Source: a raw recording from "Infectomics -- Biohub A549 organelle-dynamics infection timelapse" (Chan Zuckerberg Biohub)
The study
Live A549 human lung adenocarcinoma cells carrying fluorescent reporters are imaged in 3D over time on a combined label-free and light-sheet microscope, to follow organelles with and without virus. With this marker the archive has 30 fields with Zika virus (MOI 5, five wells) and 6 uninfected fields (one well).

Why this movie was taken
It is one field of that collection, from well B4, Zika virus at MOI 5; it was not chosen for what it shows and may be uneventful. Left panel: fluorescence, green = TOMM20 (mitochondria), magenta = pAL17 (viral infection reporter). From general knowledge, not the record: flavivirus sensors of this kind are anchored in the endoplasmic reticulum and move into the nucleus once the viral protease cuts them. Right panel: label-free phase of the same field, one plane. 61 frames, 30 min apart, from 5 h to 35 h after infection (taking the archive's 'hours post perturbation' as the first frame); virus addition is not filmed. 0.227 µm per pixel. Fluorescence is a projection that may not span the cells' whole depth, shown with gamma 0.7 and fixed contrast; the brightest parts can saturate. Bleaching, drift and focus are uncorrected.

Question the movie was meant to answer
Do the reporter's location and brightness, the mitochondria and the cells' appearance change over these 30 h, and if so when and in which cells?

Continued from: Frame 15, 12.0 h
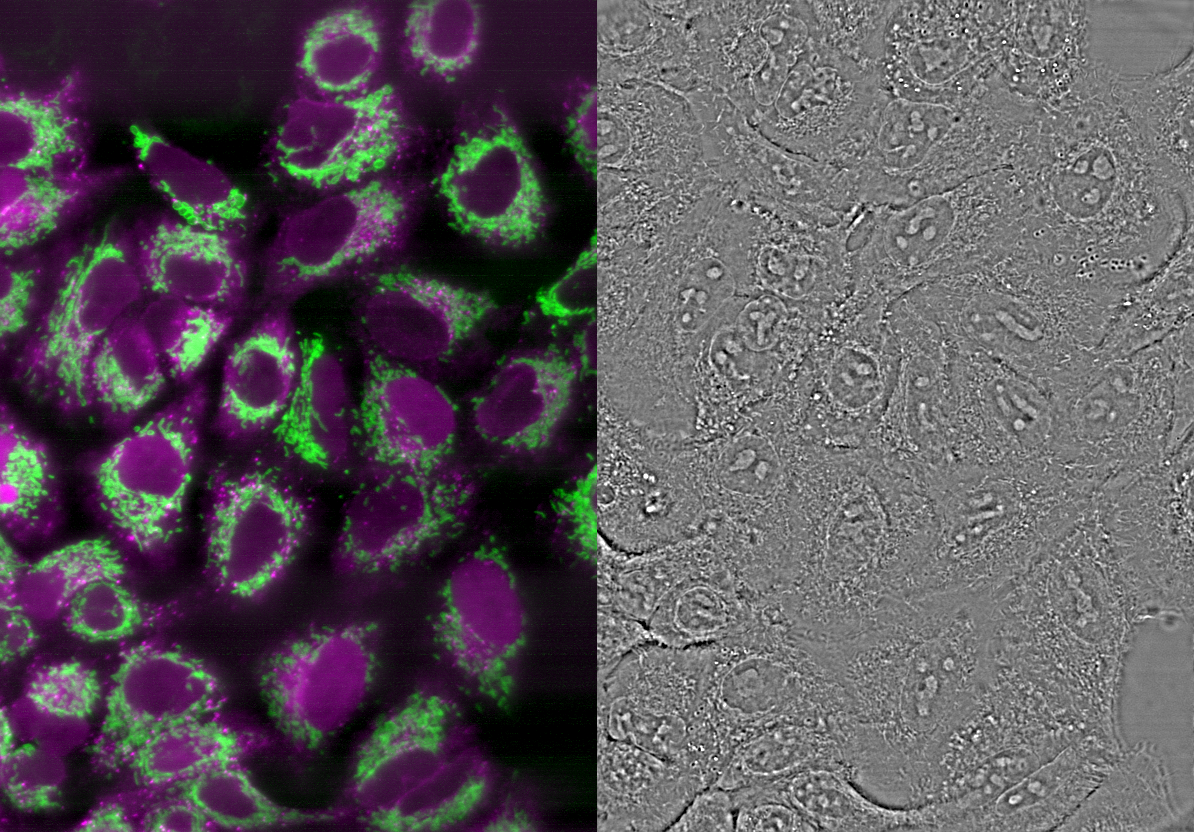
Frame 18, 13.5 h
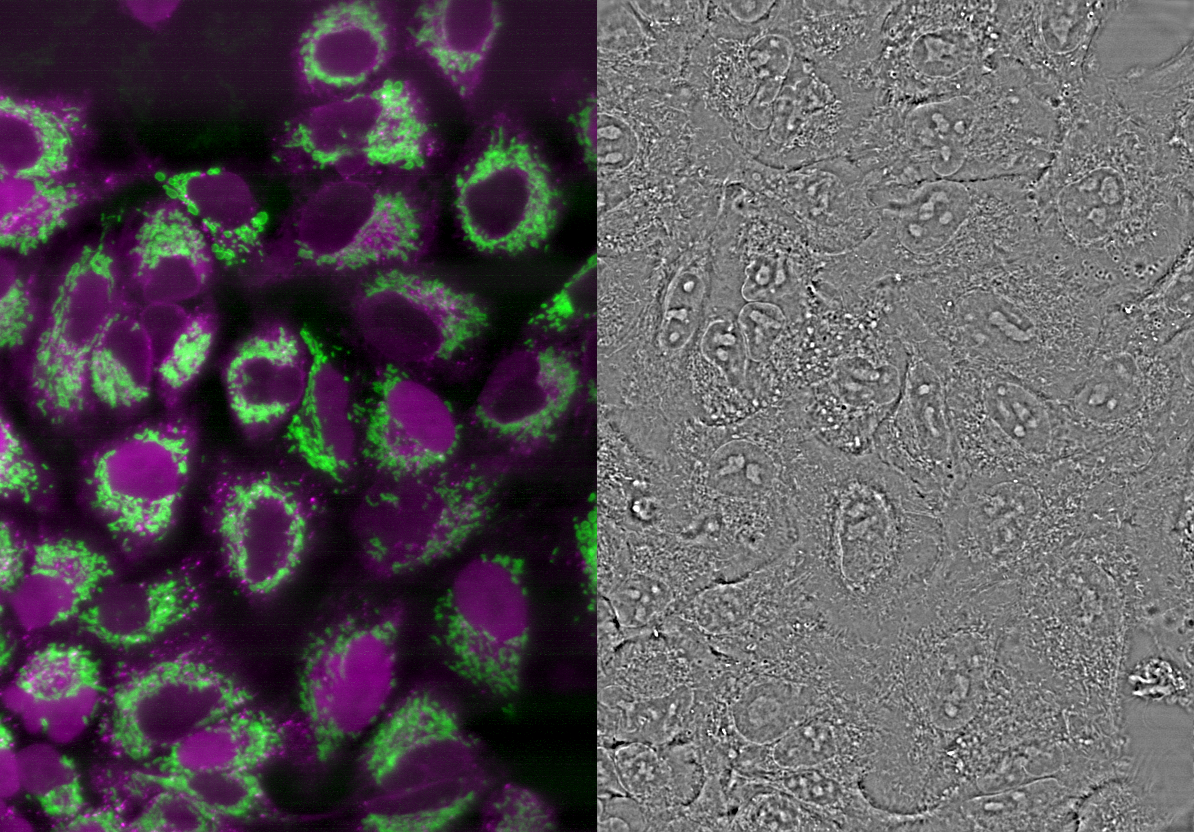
A subset of interphase cells keeps accumulating nuclear reporter, which strengthens the case for viral protease cleavage. The cell right of centre extends its gain, the left of the two in the lower half has begun to rise, and a cell left of centre joins them, its nucleus becoming more evenly filled through 13.5 h. The lower-right cell stays filled but does not gain. Several lower-left nuclei also brighten; some belong to cells that probably divided at 10-12 h, so re-import may contribute there at first. Nearby nuclei stay dim, including the oval cell between these groups, so a field-wide intensity change is unlikely, and no nucleus that could be followed in uninfected fields rises this way.

The brightening cells mostly keep threadlike mitochondria, so any cleavage precedes obvious network damage in them. Swelling instead advances in the narrow upper-left cell, where TOMM20 outlines clear rings, and rounded mitochondria mass on one side of its neighbour. Neither gains nuclear reporter strongly.

The right central daughter and a lower-left daughter open their mitochondrial rings into crescents, as post-mitotic networks redistribute. A rough, refractile body appears in the lower-right gap at 13.5 h, probably a dead cell or debris that drifted in.

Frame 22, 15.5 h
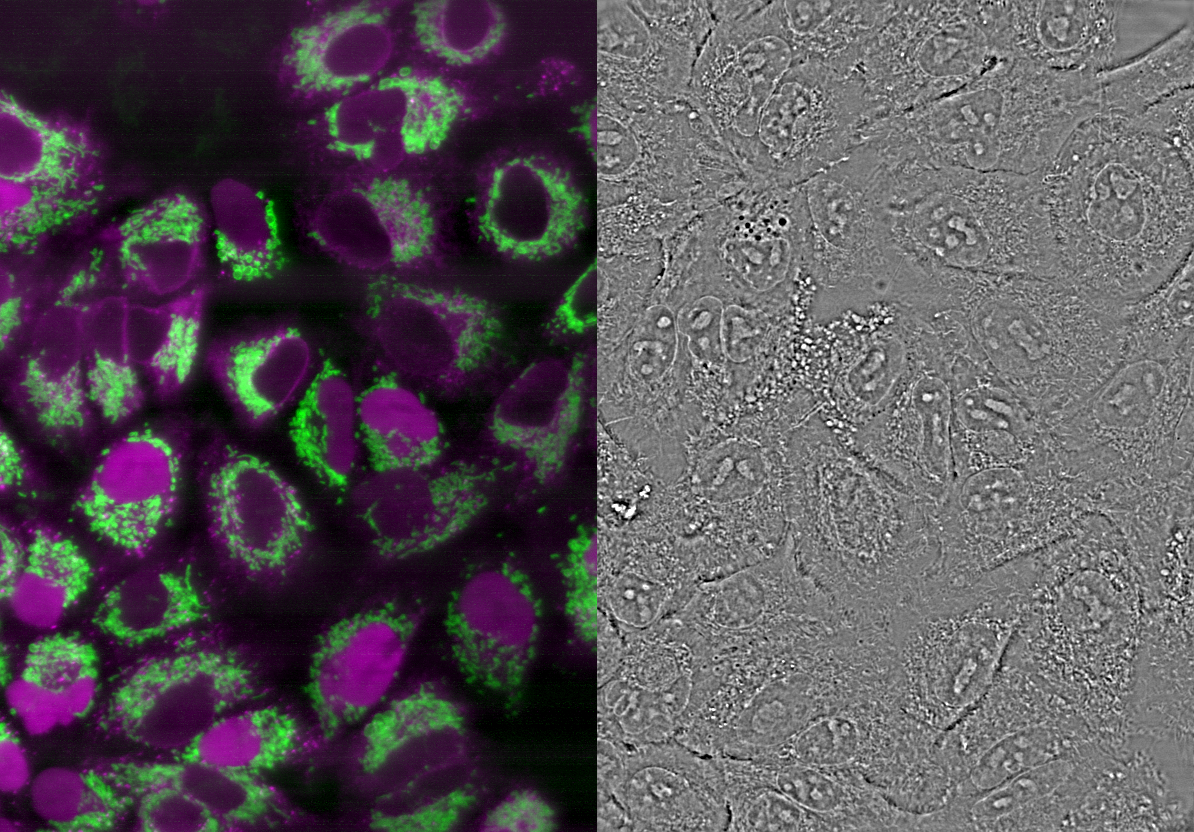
Infection-like reporter accumulation and organelle stress still run in different cells. The nuclei right of centre, left of centre and in the left of the lower-half pair keep rising to 15.5 h, some lower-left nuclei are very bright, and dim neighbours stay dim. The lower-right cell of that pair remains filled but is slowly fading, so it shows no continuing cleavage. The sustained gain elsewhere fits protease activity in a subset, without proving it. Mitochondria in the gaining cells remain extended.

In the narrow upper-left cell, by contrast, swollen mitochondria line up around the nucleus by 14.5-15.0 h and gather at one end by 15.5 h. The cell beside it, the upper daughter of the 10.0 h division, develops a cluster of dark, round vacuoles in phase, clear by 15.0 h, probably fluid-filled; viral, osmotic or light stress could cause them.

In the three-nucleus group that includes the left central daughter, reporter outlines dim nuclei, as expected of uncut sensor in the nuclear envelope and ER. Mitochondria pack to one side and refractile granules cluster nearby. Crowding could explain this, but virus-remodelled ER is possible, so a dim nucleus does not rule out infection.

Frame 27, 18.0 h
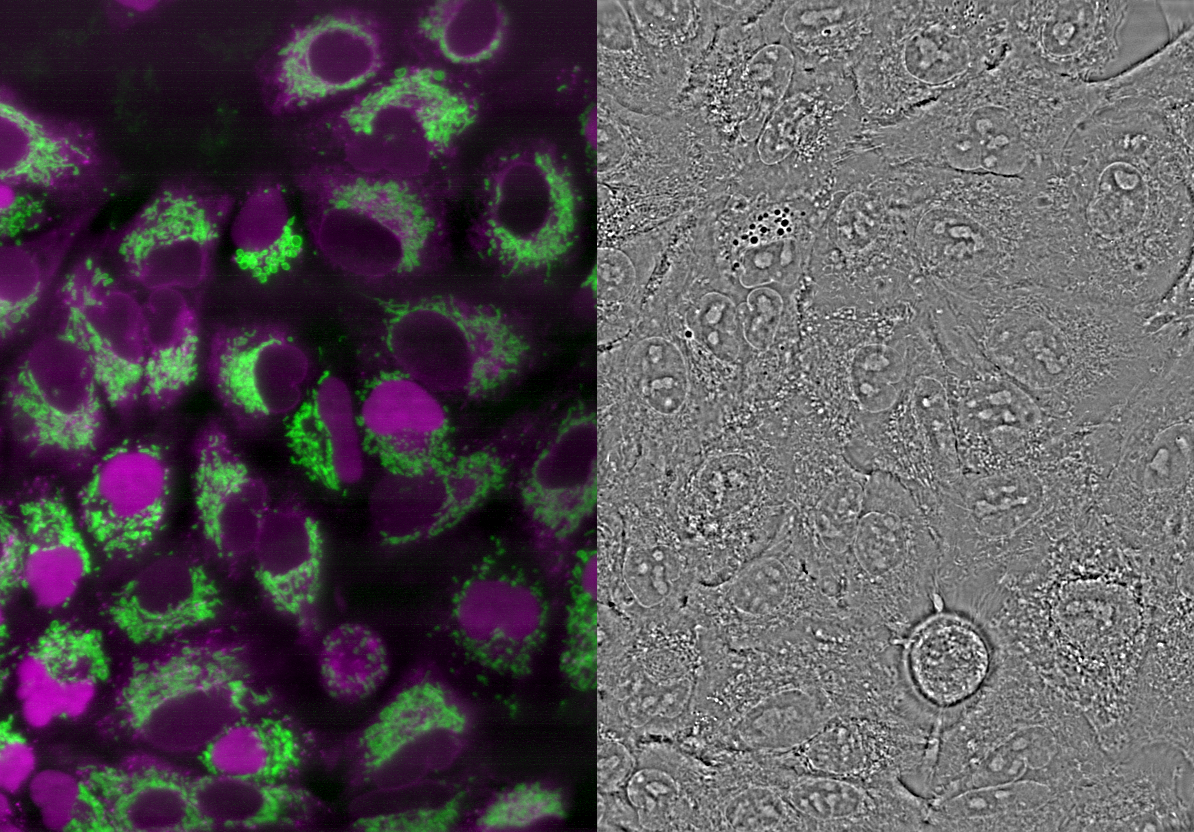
One of the reporter-bright cells in the lower half now enters a mitosis-like state, so bright nuclear reporter does not block rounding. Its nucleus looks larger and dimmer at 16.5 h, then its boundary is lost as the cell contracts by 17.0 h. At 18.0 h it is still round, held by retraction fibres, with patchy reporter and TOMM20 reduced to scattered dots. Loss of the nuclear envelope explains the released reporter, but over an hour without visible division suggests delayed mitosis or early death. The dim cell nearby, by contrast, is round at 16.0 h, divides by 16.5 h and respreads.

Other bright nuclei hold or raise their signal, except the lower-right one, which has fallen about a quarter below its 12.0 h level. Around that nucleus, mitochondria become shorter and more scattered and phase granules coarsen, so organelle stress appears here without any reporter gain.

The narrow upper-left cell's mitochondrial rings enlarge, while its nuclear reporter rises only modestly. Its neighbour's vacuoles grow without TOMM20 rims, so they are probably not mitochondria. The three-nucleus group loosens and its mitochondria spread, favouring crowding over viral remodelling.

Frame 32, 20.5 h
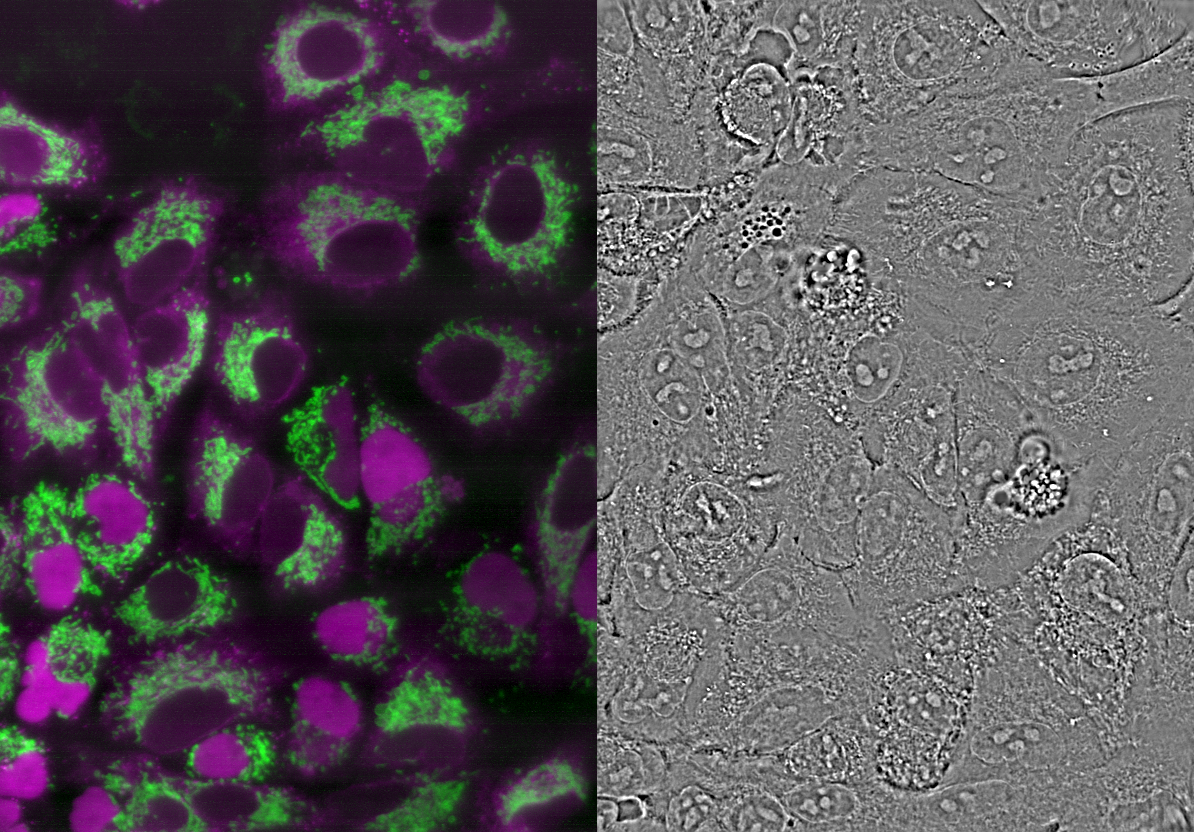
Cells now begin to die, but the two losses are cells without strong nuclear reporter. The dim cell below the bright one right of centre draws into a narrow shape by 19.0 h, then becomes a blebbed, refractile remnant at 19.5 h with almost all its fluorescence gone. The narrow cell with mitochondrial rings follows: its nucleus is lobed at 19.5 h, and by 20.0 h only a few TOMM20 specks and a blebbed body remain. Loss of the reporter suggests membrane rupture or detachment; virus, light or another stress could have killed either cell.

The cell rounded at 18.0 h divides by 18.5 h, so its mitosis was delayed rather than fatal. Its daughters refill their nuclei with reporter and become granular.

The bright cell left of centre keeps most of its signal while its nucleus indents beside a pocket cleared of mitochondria, which are short and thick. In A549 cells, Zika replication vesicles gather on one side of the nucleus as infection progresses [PMC13288479], so the pocket is possibly such a site. In the barely labelled upper-left area, cells contract and lose contact.

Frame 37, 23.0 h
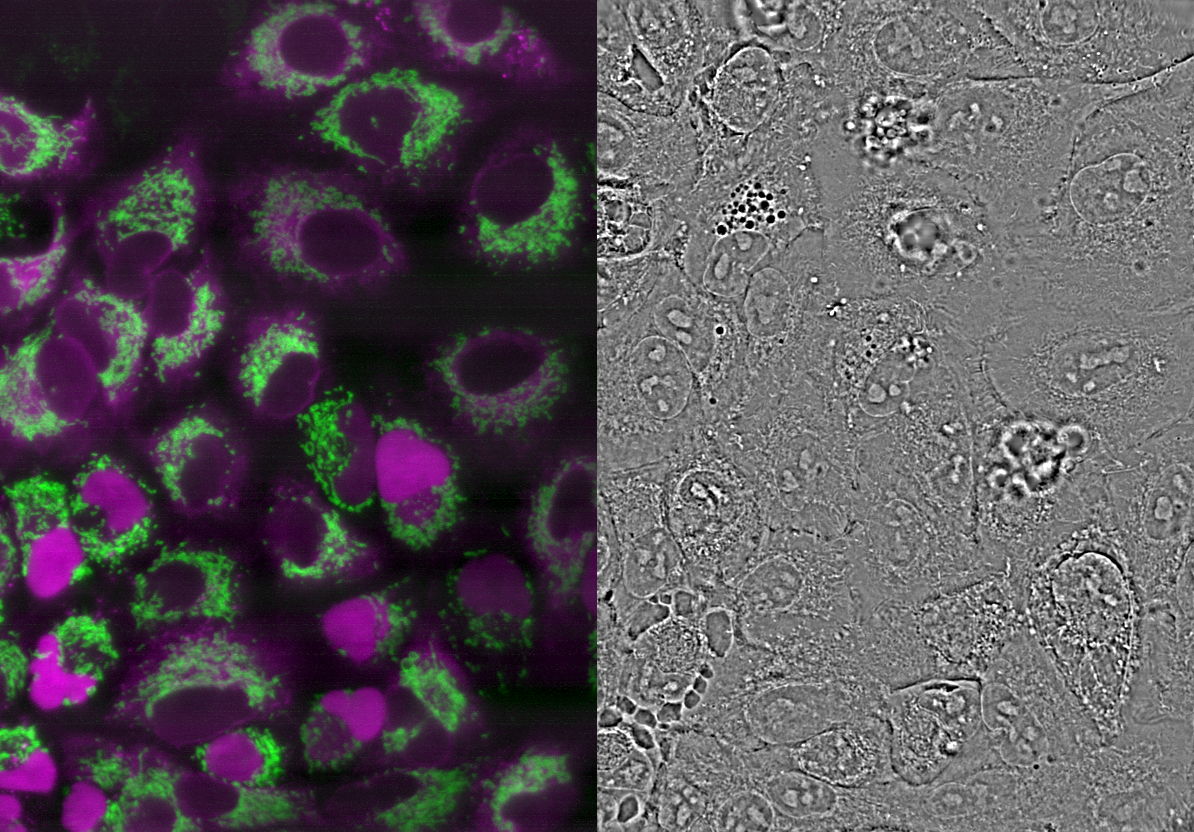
A reporter-bright cell now shows clear structural damage, so the nuclear signal and organelle stress, separate at 15.5 h, begin to converge. The lower of the two daughters from the 18.5 h division contracts from 21.0 h, gaining a sharp, angular margin in phase; its nucleus becomes compact, brighter and indented, pushed aside by a rounded cytoplasmic region. That fits the one-sided clustering of Zika replication vesicles known in A549 cells [PMC13288479], but contraction could contribute.

The lower-right cell pulls into a granular teardrop with sparse, scattered mitochondria, although its nuclear reporter has now faded to less than half its 12.0 h level. Around a very bright, lobed-nucleus cell at the lower left, large clear compartments appear by 22.0 h and multiply. They lie outside its rounded margin, between threads running to its neighbours, so they are gaps opening as the cell retracts rather than vacuoles. The indented nucleus left of centre keeps its mitochondria-free pocket.

Dim central cells mostly keep dense, threadlike networks, though they shift around their nuclei. One barely labelled upper-left cell becomes a blebbed remnant by 22.5 h; its faint reporter cannot reveal whether infection killed it.

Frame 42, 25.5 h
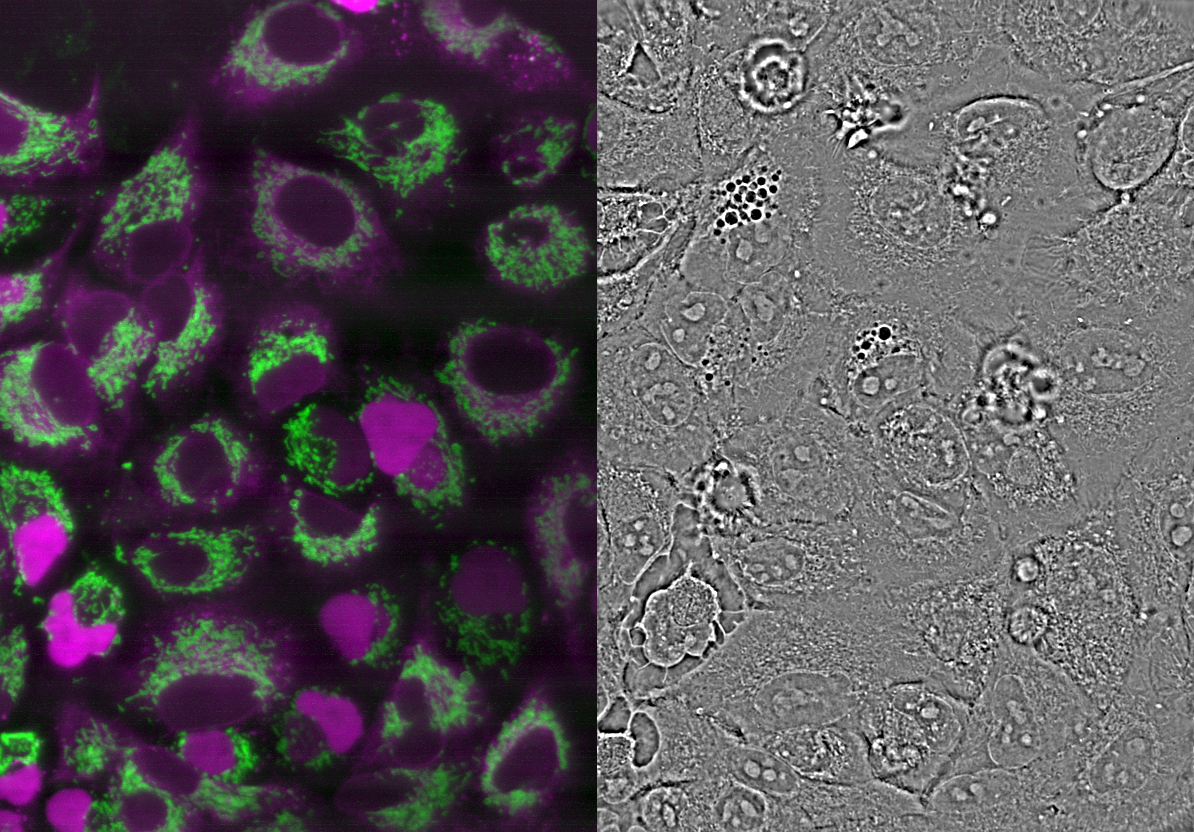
A reporter-bright cell now dies for the first time, and it is the one left of centre with the pocket suspected of being a replication site. At 23.5 h its nucleus curves further around that pocket; by 24.0 h only a few reporter and TOMM20 specks remain beneath a blebbed, refractile body. The sequence of nuclear reporter gain, indentation and loss fits virus-induced death, though one cell cannot prove it.

Beside it, the lobed-nucleus cell retracts: the clear gaps merge by 25.0 h into a moat outside its sharp margin, crossed by adhesion tethers. Its mitochondria stay threadlike. The lower-right cell, its nuclear reporter faded, instead loses its sharp outline and respreads, so its contraction was reversible.

Dim cells behave differently. One at the upper right enters mitosis by 25.0 h and is two daughters by 25.5 h. Another, above centre, the right daughter of the 8.5 h division, enlarges a cluster of dark vacuoles beside its nucleus. The vacuoles are present by 23.0 h, while nuclear reporter rises only slightly from 24.5 h, so in this cell vacuolation comes before most of any infection signal.

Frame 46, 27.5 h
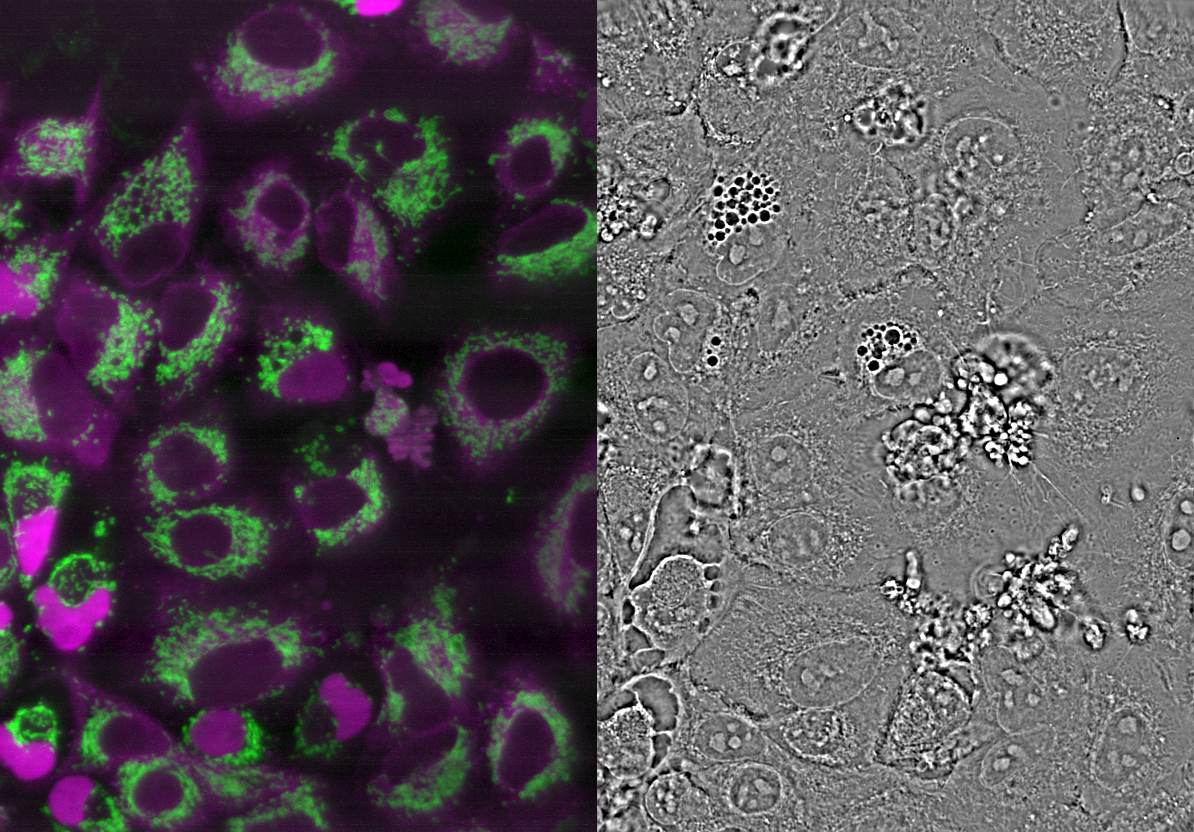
Death now speeds up, taking four cells by 27.5 h, two reporter-bright and two not. The bright cell right of centre stays intact through 26.0 h, then by 26.5 h breaks into blebs and rounded reporter-filled bodies beside clumped TOMM20, suggesting apoptotic nuclear fragmentation. The upper bright cell in the lower half, probably the indented cell's sister from the 18.5 h division, shrinks by 26.0 h and is remnants by 26.5 h. The lower-right cell, its nuclear reporter long faded, follows by 27.0 h, so its respreading was only a reprieve. A dimmer cell beside the first loses its network by 27.5 h.

Nuclear brightness alone therefore does not pick out the dying cells, and the very bright lower-left cells persist. Uninfected fields show no such build-up of refractile remnants, which points to infection of the culture; death nearby could add stress. In A549 cultures given Zika, rounding is known to begin at around 24 h [PMC9431523].

The vacuolated cell above centre now clearly gains nuclear reporter as its mitochondria become coarser and rounder. Just above it, a dim cell rounds by 26.5 h, divides by 27.0 h and respreads, so the field remains able to support division.

